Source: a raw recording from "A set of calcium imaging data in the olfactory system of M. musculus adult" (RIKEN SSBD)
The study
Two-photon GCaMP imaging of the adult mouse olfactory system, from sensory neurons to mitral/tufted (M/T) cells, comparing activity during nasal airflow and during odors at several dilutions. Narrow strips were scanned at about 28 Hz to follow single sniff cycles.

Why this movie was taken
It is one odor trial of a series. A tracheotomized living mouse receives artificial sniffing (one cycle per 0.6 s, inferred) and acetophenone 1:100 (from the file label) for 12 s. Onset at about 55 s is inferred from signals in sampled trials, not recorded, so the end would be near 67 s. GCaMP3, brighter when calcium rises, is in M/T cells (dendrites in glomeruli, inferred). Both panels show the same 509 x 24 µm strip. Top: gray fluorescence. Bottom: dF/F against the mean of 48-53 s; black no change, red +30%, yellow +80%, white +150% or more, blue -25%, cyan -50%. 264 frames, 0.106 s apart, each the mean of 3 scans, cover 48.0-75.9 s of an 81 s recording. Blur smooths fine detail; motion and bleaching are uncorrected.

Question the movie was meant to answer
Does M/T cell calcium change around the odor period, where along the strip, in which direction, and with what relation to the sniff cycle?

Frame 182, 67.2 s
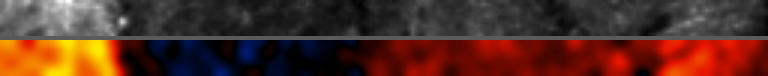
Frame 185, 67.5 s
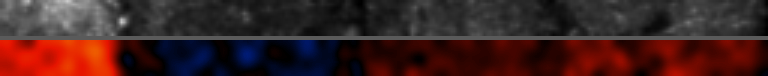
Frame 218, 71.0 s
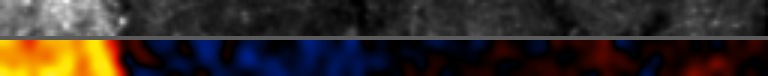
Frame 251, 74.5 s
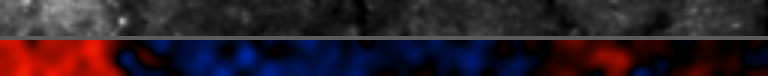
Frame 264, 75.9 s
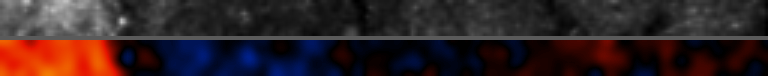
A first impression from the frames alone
M/T cells miss one sniff-timed pulse at the inferred odor end, then resume for at least 8 s, while their in-step partner stays silent. Seen: through the inferred odor period these two territories rise together on every cycle. Around 67.4 s both miss a pulse. The brighter end falls to about +17% at 67.8 s, climbs to about +57% by 68.2 s, and still pulses every 0.6 s at 75.9 s. The territory past the gap reaches baseline and stays there. The pulses return almost on the old clock, and airflow produced only a 1-2% ripple here before the odor. Inference: residual odor on sensitive receptors could explain the later pulses, but residual odor should be highest right at the end, when the pulse is missing. Other possibilities are a brief flow interruption at valve switching, a transient OFF inhibition of M/T cells, or a lasting sensitization to airflow.

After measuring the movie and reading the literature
One sniff skipped as odor ends, then resumes
When a 12-second odor ends, one spot in a mouse's smell center almost fails to respond to exactly one sniff and then responds to every sniff for about 7 to 8 seconds more, while a neighbor that had pulsed with it falls almost silent; this happened in all four trials of one odor, and a quirk of odor delivery, which was not recorded, is the likeliest cause.

First, what could not be tested: odor and airflow at the nostril were not recorded, sensory terminals were not imaged here, and no blank trial or other dilution was available. The event is seen; its cause is not.

Two territories of this strip, most likely two glomeruli, rise together on every artificial sniff. As the odor ends both miss one pulse; the bright one (A) then resumes and its partner (C) does not. This holds in 4 of 4 trials of one strip and one odor, apparently one animal. In trial 4 the odor starts 1.0 s later and the skip moves with it. The later 12-14 pulses keep the old 0.600 s clock, about 60 ms late. All five column bins of A skip and return, and all seven of C fail to return, in every trial. The skipped pulse is 6-24% of normal by fit, and added test pulses were recovered. Image shift, repeated frames, saturation, three-scan averaging and excerpting do not explain it.

Two corrections to the reader: C keeps its small airflow ripple, and A's after-odor pulses are 8-10 times its own airflow ripple. They fall between odor pulses and airflow ripple in timing.

I favor, at about 55%, one sniff of nearly clean air at the valve switch, followed by residual acetophenone that only the more sensitive glomerulus detects. The shared loss, step-like return and slow waning fit. Three results do not fit easily. Latency stays fixed in three trials while amplitude about halves. The raw upstroke of the first returning pulse is at least as large as in odor, although the fit puts it at 79-90%. And odor must dip and then rise.

A lost sniff would be trivial. C shows a small shoulder in the missed cycle in 4/4 trials, at or above its airflow ripple, so some air probably moved; a partial flow drop remains possible, and the same remnant in A is not significant. OFF suppression and one-cycle sensory adaptation keep about 25% together. OFF excitation in the neighboring territories was absent in seven of eight tests and present in one.

The source paper was not found, so whether it plots this is unknown. The nearest opened paper, PMC8059884, describes glomeruli whose input outlasts odor; OFF responses are also known. Persistence is therefore a known kind. What is left as new is the one-sniff skip before it, which needs an odor trace before it is called biology.

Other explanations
1. The sniff itself was lost or weakened at the switch (about 15%). For: simple. Against: C shows a small shoulder in the skipped cycle in 4/4 trials, 0.06-0.15 depending on trial and assumed baseline, at or above its airflow ripple (about 0.065 peak-to-peak). Airflow or a trace of odor could make it, and either needs some flow. It assumes exponential decay, and a partial flow drop is not excluded. In A the same remnant is not significant (0.08-0.10, SE 0.06).
2. Brief OFF suppression of M/T cells (about 15%). For: precise repetition; OFF responses are published (PMC3578271, PMC4219419). Against: A's fall is fitted by smooth decay (tau 0.5-0.7 s); C loses the same pulse. OFF excitation elsewhere: in 7 of 8 territory-trial tests (D and E) the change at offset was within the range of other in-odor times; territory E in trial 1 exceeded it (0.145 against a maximum of 0.092), and D and E changes differ in sign between trials. An inhibitory source outside the strip is untested.
3. Sensory-neuron adaptation that recovers within one cycle (about 10%). For: needs only plain washout, and would fit the large pulse 21. Against: no ramp.
4. Lasting sensitization of A to airflow (about 5%). For: ripple 8-10 fold above pre-odor; constant latency fits a fixed airflow drive. Against: about 50 ms earlier than A's own airflow ripple; needs a separate cause for the skip.
5. Imaging or display artefact (<1%): checks.

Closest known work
Nearest opened: PMC8059884 (passages): glutamate input to M/T dendrites; some glomeruli show prolonged increases returning slowly to baseline after odor offset, and odor-specific clearance from the epithelium is proposed for differences in inhalation coupling. Same: input outlasting odor, differing between glomeruli. Left as new: the single skipped cycle at offset followed by sniff-locked return.
PMC6597857 (passages): artificial inhalation with two-photon imaging of M/T cells at 0.25 Hz; no offset skip in the passages.
PMC3578271 (passages): OFF responses in 3% of responding juxtaglomerular cells and 2% of glomerular regions; calcium rises at offset, not a skip and return.
PMC4219419 (passages): 15 s odors; mitral cells occasionally show OFF responses, none in almost 1000 tufted cell-odor pairs; no cycle skip in the passages.
PMC4672005 (passages): flows tuned to minimize pressure shock at valve switching, odor checked by PID; shows that switching needs checking.
Not opened: PMC3761593 (odor 'afterimage', Patterson 2013), not in the open collection; Matsumoto 2009, persistent mitral discharge, title only.

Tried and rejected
Image shift, frame repetition, saturation and black clipping as causes. The first shift script failed and was rewritten. A lost sniff: tested with C's shoulder, disfavored but not excluded. A peak-minus-flanks measure of C's gap ripple was near zero, against a remnant, but is biased downward on a decaying curve; replaced by decay-plus-pulse fits. Raw-upstroke test at pulse 20 also finds nothing, as a small pulse on a falling curve gives no upstroke. Pulse fits in C after odor scatter with baseline (0.04-0.32 of in-odor), so lock-in and folded values were preferred. OFF excitation in D and E: one of eight tests exceeded its null. Trial 3 was not available.

